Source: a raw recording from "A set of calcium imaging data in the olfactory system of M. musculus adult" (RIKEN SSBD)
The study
In vivo two-photon GCaMP imaging of the adult mouse olfactory system, from sensory neurons to mitral/tufted cells. The collection was made to compare activity during nasal airflow and during odors at several dilutions.

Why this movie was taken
It is the butyric acid 1:2700 trial (odor and dilution inferred from the file label); the series also has 1:900, 1:300, a blank and 'Hex' 1:100. The mouse is tracheotomized, with artificial sniffing at one cycle per 0.6 s (inferred). GCaMP3 is in mitral/tufted cells, probably dendrites in glomeruli (inferred). Both panels show the same 509 x 24 µm strip. Top: fluorescence in gray, fixed contrast, lightly smoothed. Bottom: dF/F against the mean of 48-53 s, 4 µm blur: black no change, red +30%, yellow +80%, white +150% or more, blue -25%, cyan -50%. Frames are 0.106 s apart, each the mean of 3 scans, covering 48.0 to 69.8 s of a 73 s recording. Stimulus times are not recorded; odor onset near 55 s is inferred from other trials sampled in the series, and the offset is unknown. There is no motion or bleaching correction and detector offset is not subtracted, so drift can mimic signal.

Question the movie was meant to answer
Does fluorescence along the strip change during the odor trial, and if so where, when, in which direction, and with any relation to the sniff cycle?

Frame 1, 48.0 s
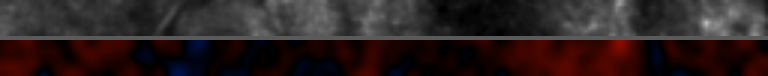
Mitral and tufted cells, the output neurons of the olfactory bulb, are near rest here, before the inferred odor onset. Each principal cell normally sends a primary dendrite into one glomerulus, where its tuft receives glutamate from sensory axons that share one odorant receptor. Periglomerular and short-axon cells there can restrain or silence the tuft. GCaMP3 reports the calcium that enters as the tuft depolarizes and fires, and it lags the spikes. The strip's mottled bright patches are probably dendritic tufts in several glomeruli, with dimmer gaps between them, and a thin oblique line may be a dendrite or a small vessel edge.

Because the mouse breathes through a tracheotomy, artificial sniffing sets nasal airflow. In other work, airflow alone can drive sensory neurons and pace mitral/tufted cells, so the trial asks what dilute butyric acid adds to or subtracts from that rhythm.

Calcium is not perfectly flat: the patch beyond the widest dim gap sits modestly above its baseline mean, strongest at a bright spot, while most other tissue is within a small fraction of its own mean. One sniff phase, spontaneous firing or slight movement could explain this, and a single frame cannot separate them. No odor response can be claimed yet.

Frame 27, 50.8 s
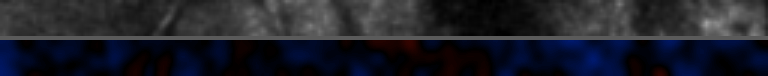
Mitral and tufted cell dendrites are still in baseline, and their calcium rises and falls about once per 0.6 s sniff instead of holding a steady level. The raised patch at 48.0 s was one crest: the patch beyond the wide dim gap swings by about 7% either side of its mean, cresting near 48.6, 49.2, 49.8 and 50.4 s and dipping between. Sniff-paced sensory input is the likely driver; in other work sensory neurons and bulb output neurons lock to the sniff without added odor (PMC7378796).

The crest does not arrive everywhere at once. The last patch, past the narrow dim band, leads this neighbour by about 0.1 s, and the patch just before the wide gap also follows it, perhaps because glomeruli differ in airflow drive or timing. Such delays argue against a uniform brightness change. Landmarks shift by well under a micron, too little for sideways movement to cause these swings, although movement in depth remains possible. An odor response must exceed this rhythm or outlast it.

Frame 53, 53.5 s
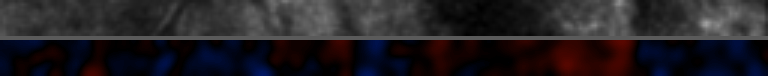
Mitral/tufted dendrites remain in their pre-odor rhythm, with modest calcium rises that return to or below baseline on every 0.6 s cycle. The patch beyond the wide dim gap crests near 51.0, 51.6, 52.2, 52.8 and 53.4 s, by roughly 4-13% above its mean, and dips to 5-10% below it between crests. No cycle is skipped, so airflow-paced input is now well supported, although some rhythmic movement in depth could share this period.

The tufts do not rise identically. The last patch crests about 0.1 s before its neighbour on each cycle, so at 53.5 s it has already fallen to baseline while the neighbour is still raised. That is a phase difference rather than a missed response, and fits glomeruli receiving separately timed sensory input or local inhibition. The oblique line follows the rhythm with only a few percent of change. Nothing yet outlasts the cycle, so these rises are not evidence of an odor response.

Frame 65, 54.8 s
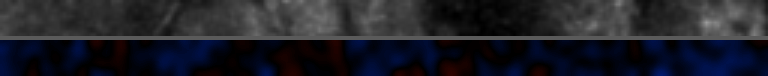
Mitral/tufted dendrites are still fluctuating around baseline just before the inferred odor onset, with no sustained change. The last patch rises by about 7% at 53.9 s and 9% at 54.5-54.6 s, falling to or below baseline in between. This spacing fits one 0.6 s sniff cycle, so airflow-paced glutamate release remains plausible. Its neighbour, raised at 53.5 s, barely participates in the crest near 54.0 s and reaches only about 5% at 54.6 s, so airflow drive varies from cycle to cycle and between tufts.

The neighbour's fall from about 7% above to 6% below its mean between 53.5 and 53.7 s is the ordinary falling phase, and much of the strip declines with it. Its speed is not out of reach for the indicator: a GCaMP3 decay constant of about 150 ms has been reported from high calcium (PMC4429559). Slight movement may still add to it. By 54.8 s most tissue is again near or below its mean, leaving no visible odor-related excitation or lasting suppression.

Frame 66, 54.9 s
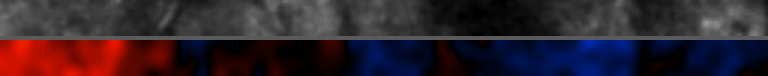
The mitral/tufted dendrites at the start of the strip, up to the oblique line, are abruptly excited, which is the first change clearly larger than the baseline rhythm. Their GCaMP3 signal goes from near or slightly below baseline to roughly 20-25% above it within about 0.1 s. The whole segment brightens together and the rise falls off near the line, as expected if many tufts in one glomerulus receive a synchronous glutamate volley from sensory axons sharing a receptor. Because calcium reports lag spikes, firing probably began slightly earlier.

The timing fits the inferred odor onset near 55 s, so butyric acid reaching its sensory neurons is the likely trigger; the series' blank trial shows no such jump in this segment. Movement is a weaker explanation: landmarks stay in place and other patches do not brighten similarly. Tissue on both sides of the wide gap is modestly below its mean, but close to the range of earlier fluctuation, so it is not evidence of lateral inhibition. One frame cannot yet show whether the response lasts.

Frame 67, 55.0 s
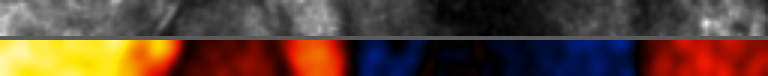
The mitral/tufted response is building fast and recruiting more dendrites. In about 0.1 s the first segment climbs from roughly 30% to 80% or more above baseline. A narrow patch between the oblique line and the wide dim gap, nearly at its mean one frame earlier, jumps to roughly 50%, and the last patch goes from slightly below its mean to about 30%.

The excitation is patchy: it drops sharply just past the oblique line, tissue between the first two active patches rises only weakly, and tissue around the wide gap stays slightly below its mean. Such borders fit separate glomeruli whose receptors differ in sensitivity to butyric acid, and argue against movement or a global brightness shift. The first segment's lead probably reflects stronger or earlier sensory input, though tuft inhibition could also delay the others. The last patch also fluctuated before the odor, so airflow drive may contribute there. The unchanged dim tissue still gives no evidence of new suppression.

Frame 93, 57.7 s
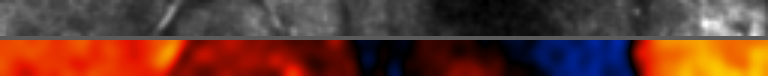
The mitral/tufted dendrites pass from a fast onset response into a glomerulus-specific phase, with sniff pulses already riding on it. The first segment reaches the 150% display ceiling by about 55.2 s, stays there past 56 s, then declines to about 37% by 57.7 s. The narrow patch peaks near 140% across its width at 55.4 s, drops to about 60% within half a second, then pulses at shrinking height. The last patch recruits stepwise: successive sniffs bring about 40, 80, 95 and 100%, with deep troughs between, so the fall to about 60% at 57.7 s is a sniff trough. The fast decline probably reflects adaptation or feedback inhibition by periglomerular cells; the build-up could reflect facilitating sensory glutamate release, as seen in other work (PMC8059884).

The patch just before the wide gap loses its airflow rhythm from onset until about 56.8 s, staying just below its mean. In the blank trial it pulses more strongly over these seconds, so odor-evoked suppression is likely. Tissue beyond the gap also no longer rises above its mean, but it drops in the blank too.

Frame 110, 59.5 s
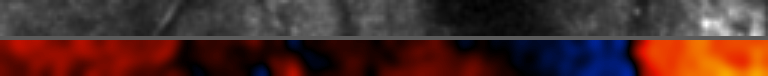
The mitral/tufted dendrites in the active glomeruli keep following the sniff cycle on top of a fading odor response. Calcium in the last patch peaks near 58.0, 58.5 and 59.1 s, and the first segment with it or within 0.1 s, matching the inferred 0.6 s cycle. Each airflow pulse probably renews sensory glutamate release. The last patch now crests about 0.2 s before the tissue beside it, twice its pre-odor lead, so odor input probably drives it earlier in the sniff than airflow alone did.

The glomeruli diverge beneath that rhythm. The first segment's peaks shrink from about 60% to 40% and the narrow patch's from about 25% to 13%, whereas the last patch still reaches nearly 90%. Adaptation or feedback inhibition could explain the decline. The patch just before the wide gap has regained its own later rhythm.

Tissue before the last patch stays about 5-14% low, with its airflow crests reduced. Its similar fall in the blank trial makes slow drift unlikely, but also shows that the full butyric acid stimulus is not needed; altered flow or trace odor during delivery could contribute.

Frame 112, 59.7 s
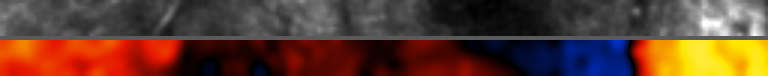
Another sniff pulse re-excites the mitral/tufted dendrites of the responding glomeruli. GCaMP3 in the first segment climbs from about 16% above baseline to 35% over two frames. The last patch goes from roughly 50% to nearly 80% in the first 0.1 s, then holds. Both rises fall about one 0.6 s cycle after the 59.1 s peak, so renewed glutamate release from sensory axons remains the likely cause, and butyric acid is probably still reaching the receptors.

The narrow patch joins weakly, rising from near baseline to about 12%. Its tufts are therefore still driven by the sniff, but far less than at onset, perhaps through adaptation or local inhibition. The patch before the wide gap has not yet risen, and this selectivity, with landmarks steady, argues against movement as the main source of the pulse.

Tissue bordering the last patch stays about 11% low while its neighbour surges. It carries only a shallow, later rhythm, as if a sustained reduction were superimposed on its usual airflow drive.

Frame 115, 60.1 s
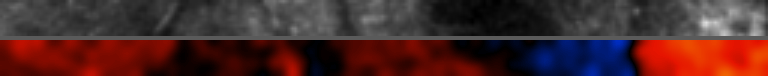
The mitral/tufted dendrites of both responding glomeruli are in the falling phase of the sniff cycle, probably because glutamate release wanes between airflow pulses while calcium is cleared. From 59.7 to 60.1 s, GCaMP3 in the last patch drops stepwise from about 80% to 36% above baseline, and the first segment more than halves too, to about 16%. A reported GCaMP3 decay constant of about 150 ms (PMC4429559) makes it plausible that this is largely calcium clearance and indicator decay, so firing may have stopped well before the trough.

The patch just before the wide gap runs out of step: it rises to about 17% at 60.0 s, then eases as the others keep falling. It crests about 0.2 s after the last patch, as on the preceding cycles. Its own airflow-driven timing explains this, now that the last patch is driven earlier in the sniff. The opposite direction also argues against a uniform brightness or focus change.

Tissue bordering the last patch crests faintly at the same later time, from about 11% to 6% below its mean, so its airflow rhythm persists in reduced form.

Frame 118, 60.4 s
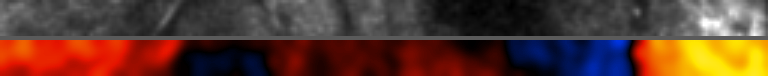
The next airflow pulse re-excites the mitral/tufted dendrites of the responding glomeruli, but not at quite the same moment. The last patch turns first, rising from about 36% to 53% above baseline by 60.2 s while the first segment slips to about 13%. Both then jump by 60.3 s, to roughly 80% and 27%, and level off by 60.4 s, about one 0.6 s cycle after the previous peak. The rise is faster than the preceding fall, as expected if synchronous glutamate release and spiking load calcium quickly and clearance is slower.

The last patch also led the first segment before the odor, by about 0.12 s, so this order is the usual one for the two glomeruli. The first segment's lead at onset was the exception, as expected if its sensory neurons respond sooner to the arriving odor. The lag during the odor is shorter than before it.

The narrow patch rises too, but only to about 9%. The tissue beside the last patch stays about 11% low during this pulse.

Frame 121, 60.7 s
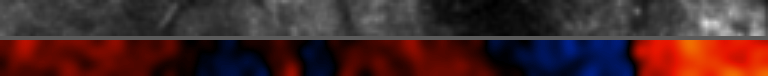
The mitral/tufted dendrites of both responding glomeruli fall back together into another sniff trough, probably because sensory glutamate release lapses between airflow pulses. From 60.4 to 60.7 s, GCaMP3 in the last patch drops from about 77% to 36% above baseline, mostly in the first 0.2 s, and the first segment falls from about 30% to 12%. Both troughs nearly match those one cycle earlier, so the response is roughly holding from cycle to cycle. The last patch's raised floor could be calcium signal not yet cleared before the next pulse, or firing that continues between pulses.

The patch just before the wide gap again runs out of step, cresting at about 17% near 60.5 s while its neighbours fall. This repeats its 60.0 s rise one cycle later and supports an airflow-paced input with its own phase, slightly stronger than before the odor.

The deficit beside the last patch eases to about 5% at 60.6 s, then returns. The same easing came at 60.0 s, so its remaining fluctuation is sniff-paced, on the tissue's own timing.

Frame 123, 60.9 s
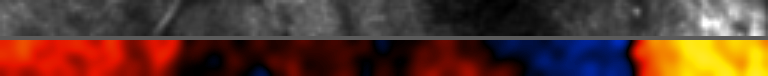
The next airflow pulse re-excites the mitral/tufted dendrites of both responding glomeruli, and the last patch leads again. Its GCaMP3 signal climbs from about 36% above baseline to 65% by 60.8 s, while the first segment stays near 13%. By 60.9 s the last patch reaches about 77% and the first segment jumps to about 27%. This repeats the order of one cycle earlier and of the pre-odor rhythm, so it is better read as a standing phase difference between the glomeruli than as a delay created by the odor. Different airflow drive or tuft inhibition could set it.

Fine texture and the oblique line sharpen at 60.8 s without brightening the first segment, so slight movement does not readily explain the sequence.

The patch just before the wide gap falls to a few percent above its mean as the others rise, keeping its later timing. The narrow patch adds a weak pulse to about 7%. The deficit beside the last patch returns to about 10-11% between its own small crests.

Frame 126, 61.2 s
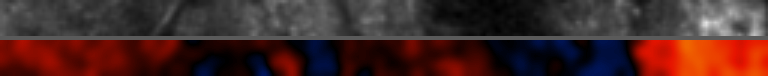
The mitral/tufted dendrites of both responding glomeruli enter another sniff trough, and the last patch again turns first. Its GCaMP3 signal eases from about 77% to 64% above baseline at 61.0 s, while the first segment holds near 26%. Both then fall, to roughly 38% and 13% by 61.2 s, close to the two previous troughs. The lag seen on the rise thus reappears on the fall, as a real phase offset should. The similar floors suggest the odor response is still nearly holding, although its crests decline slightly.

The patch just before the wide gap crests at about 9% near 61.0 s, one cycle after its 60.5 s crest, so its out-of-step rhythm continues at lower height.

The deficit beside the last patch shrinks to about 1% at 61.1 s, its highest crest since odor onset, and partly returns. This is on its usual sniff phase, but the crest is larger than before, so the reduction of its airflow drive may be starting to lift while its neighbour is still strongly active.

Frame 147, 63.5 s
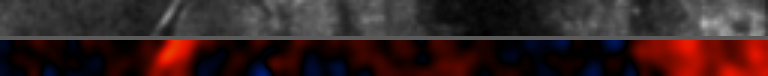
The first glomerulus's mitral/tufted dendrites drop out of the response, while the last patch keeps pulsing at a falling level. GCaMP3 in the first segment misses the pulse expected near 61.5 s, at only about 4% instead of 27%, and then stays within about 3% of its mean. The last patch's crests fall from about 74% at 61.5 s to 70, 52 and 36%, and it is below 20% by 63.5 s. Odor ending near 61-61.5 s would fit, with residual odor or prolonged glutamate release sustaining the last patch; such slow returns occur in other work (PMC8059884).

The tissue beside it regains its airflow crests from 61.8 s, at nearly pre-odor size. It recovers at the same time in the blank, and here its strongly active neighbour does not prevent recovery, which weakens inhibition from that patch as the cause. The last patch now leads it by up to 0.3 s.

The oblique line climbs to about 40% at its brightest while the tissue around it stays near baseline. Calcium in a thin process is possible; a shift in depth is not excluded, but the small sideways movement cannot produce it.

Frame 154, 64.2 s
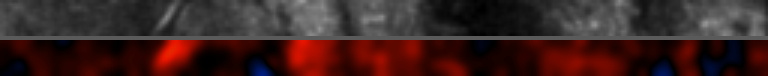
The last patch's mitral/tufted dendrites are losing the rest of their odor-period calcium, while the narrow patch begins to be excited again. GCaMP3 in the last patch pulses weakly from about 12% to 20% above baseline at 63.8 s, then falls to near baseline by 64.2 s, so its sensory drive is probably waning. The narrow patch, slightly below its mean since about 61.5 s, climbs from about 3% at 63.9 s to 21% by 64.2 s. It may be released from inhibition or recovering from adaptation. The first segment does not join.

The tissue bordering the last patch falls to about 10% below its mean at 63.9 s and reaches 12% above it by 64.2 s. That is its full airflow rhythm restored, on its own sniff phase, so the swing opposite to its neighbour does not require lateral inhibition.

The patch just before the wide gap crests at about 13% near 63.6 s, ebbs, and rises again by 64.2 s. Its one-cycle spacing continues the airflow rhythm seen during the odor. The oblique line stays raised.

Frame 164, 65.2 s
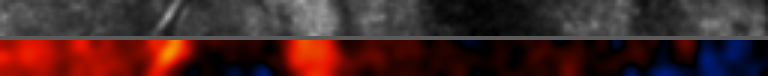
The mitral/tufted dendrites of the first glomerulus are pulsing again, so their drop-out by 63.5 s was not permanent. Their GCaMP3 signal reaches about 16% above baseline at 64.7 s, returns to 4% by 65.0 s, then jumps to about 21% at 65.2 s. That spacing fits one sniff cycle, so airflow-driven glutamate release recovering from adaptation or inhibition is plausible, while lingering odor cannot be excluded. The oblique line brightens in the same frames, so some focal movement may contribute.

The narrow patch between the line and the wide gap returns more strongly: it climbs to about 40% at 64.8 s, eases to 25%, and rises again to 34% by 65.2 s. Its floor is now well above baseline, through slow calcium clearance or continued firing. The blank trial shows no such return in either region, which points to an after-effect of odor rather than ordinary drift.

The last patch falls from about 14% at 64.4 s to 5% below its mean at 65.2 s, so its odor elevation is gone. Its bordering tissue swings by about 5% either side of its mean, its ordinary airflow rhythm.

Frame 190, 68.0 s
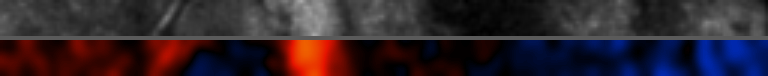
The mitral/tufted dendrites of the narrow patch between the oblique line and the wide gap now have the strongest calcium elevation in the strip, and it pulses with every sniff. Their GCaMP3 signal crests at about 53% at 65.5 s, 68% at 66.0 s and 71% at 66.6 s, then about 55% at 67.2 and 67.8 s, with troughs falling to about 30-40%. Airflow therefore seems to drive these tufts far harder than before the odor, perhaps because inhibition has lifted or sensory input rebounds. Focal drift is unconvincing: similar late rises follow the other odor trials in the series but not the blank.

The first glomerulus pulses in every cycle too, cresting at about 22-28% and falling to about 6-12%, which fits airflow pacing.

The last patch sinks to about 10-14% below its mean and its sniff pulses nearly vanish, while tissue just across the dim band keeps its normal rhythm around its mean. This selective loss suits post-odor suppression or weakened sensory input better than slow drift.

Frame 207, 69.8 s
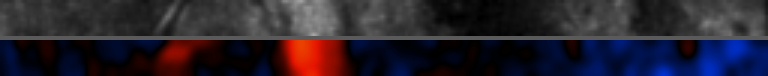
The mitral/tufted dendrites of the narrow patch between the oblique line and the wide gap keep a raised, pulsing calcium level, while the first glomerulus returns to baseline-sized pulses. The narrow patch crests at about 52% at 68.4 s and 42% at 69.1 and 69.6 s, with troughs near 20-35%. These pulses are several times larger than before the odor but on nearly the same sniff phase, so amplified airflow drive is a better description than steady firing.

The first segment rises to about 12% at 68.3 s and 5% at 69.0 and 69.5 s, falling to baseline between, matching the 0.6 s cycle. The patch just beyond the wide gap shares this rhythm at its pre-odor size. The oblique line brightens and sharpens with it, so some movement may contribute.

The last patch, once strongly sniff-locked, stays about 13-15% low with almost no pulse. In the blank trial it keeps both its level and its pulses at this time, so slow drift is a poor explanation; lasting inhibition or weakened sensory input is likelier. Neither late shift has reversed by the end.

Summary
Mitral/tufted cell dendrites take glutamate from odor receptor axons within glomeruli, where local interneurons can restrain them; GCaMP3 reports the resulting calcium. From 48 to 54.8 s every patch showed a small 0.6 s rhythm, a few to about 10% either side of its mean, with the last patch leading. At 54.9 s the first segment was abruptly excited, and by 55.0 s a narrow patch and the last patch had joined. The first segment exceeded the 150% display ceiling and the narrow patch reached about 140% by 55.4 s; the narrow patch then fell quickly, whereas the last patch built over successive sniffs to about 100% by 56.8 s. The patch before the wide gap lost its airflow rhythm for about 2 s. Sniff pulses rode on the response to about 61 s, when the first segment dropped out; the last patch faded over about 3 s. From about 64 s the narrow patch, then the first segment, pulsed again, the narrow patch to about 70% at 66.6 s. It was still raised at 69.8 s, while the last patch ended about 13% low, nearly without pulses.

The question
Largely answered. Fluorescence rises in separate regions from 54.9 s, far above baseline. The blank trial has no comparable onset, only small rises in the narrow and last patches, while 1:900 and 1:300 repeat the early pattern in these three regions, so butyric acid is the likely cause. Modulation at 0.6 s is present throughout, although no sniff signal was recorded. Offset near 61-61.5 s is inferred from the first segment's missed pulse and from recovery beside the last patch. Decreases are real but differ in origin. The patch before the wide gap is flattened at 55.0-56.8 s, unlike in the blank. Tissue beside the last patch averages about 9% low from 55 to 61 s, but does so in the blank too, so delivery or trace odor may cause it. The last patch's late low is absent from the blank. The oblique line's late rise also follows odor trials only; small sideways movement cannot explain it, but a shift in depth could.

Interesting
1. The narrow patch and first segment, excited at 55 s, pulse again about 3 s after the probable odor offset. This also follows 1:900, 1:300 and 'Hex' but not the blank, and for the narrow patch starts about 1 s later at the two higher butyric doses. Airflow drive may rebound after adaptation or inhibition. Confidence is moderate: one trial per condition. Repeat with recorded valve times, a structural reference dye and input imaging.

2. Odor moves the last patch earlier in the sniff: its lead over the tissue beside it grows from about 0.1 s to 0.2 s, and to 0.3 s as the response fades, but does not change in the blank. Its lead over the first segment exists before odor and is not created by it. Confidence is moderate to high for the shift, low for the mechanism, which could be odor input arriving earlier than airflow input, or altered inhibition. Record the sniff signal and analyze unaveraged scans.

3. Tissue beside the last patch is reduced at 1:2700 but strongly excited at 1:900 and 1:300. Suppression giving way to excitation with dose is known in other mitral/tufted glomeruli (PMC11908152). Lateral inhibition may contribute, but the drop in the blank keeps confidence low, and elsewhere suppression usually accompanied reduced glutamate (PMC8059884). Image glutamate in this tissue across dilutions and with a clean-air valve switch.

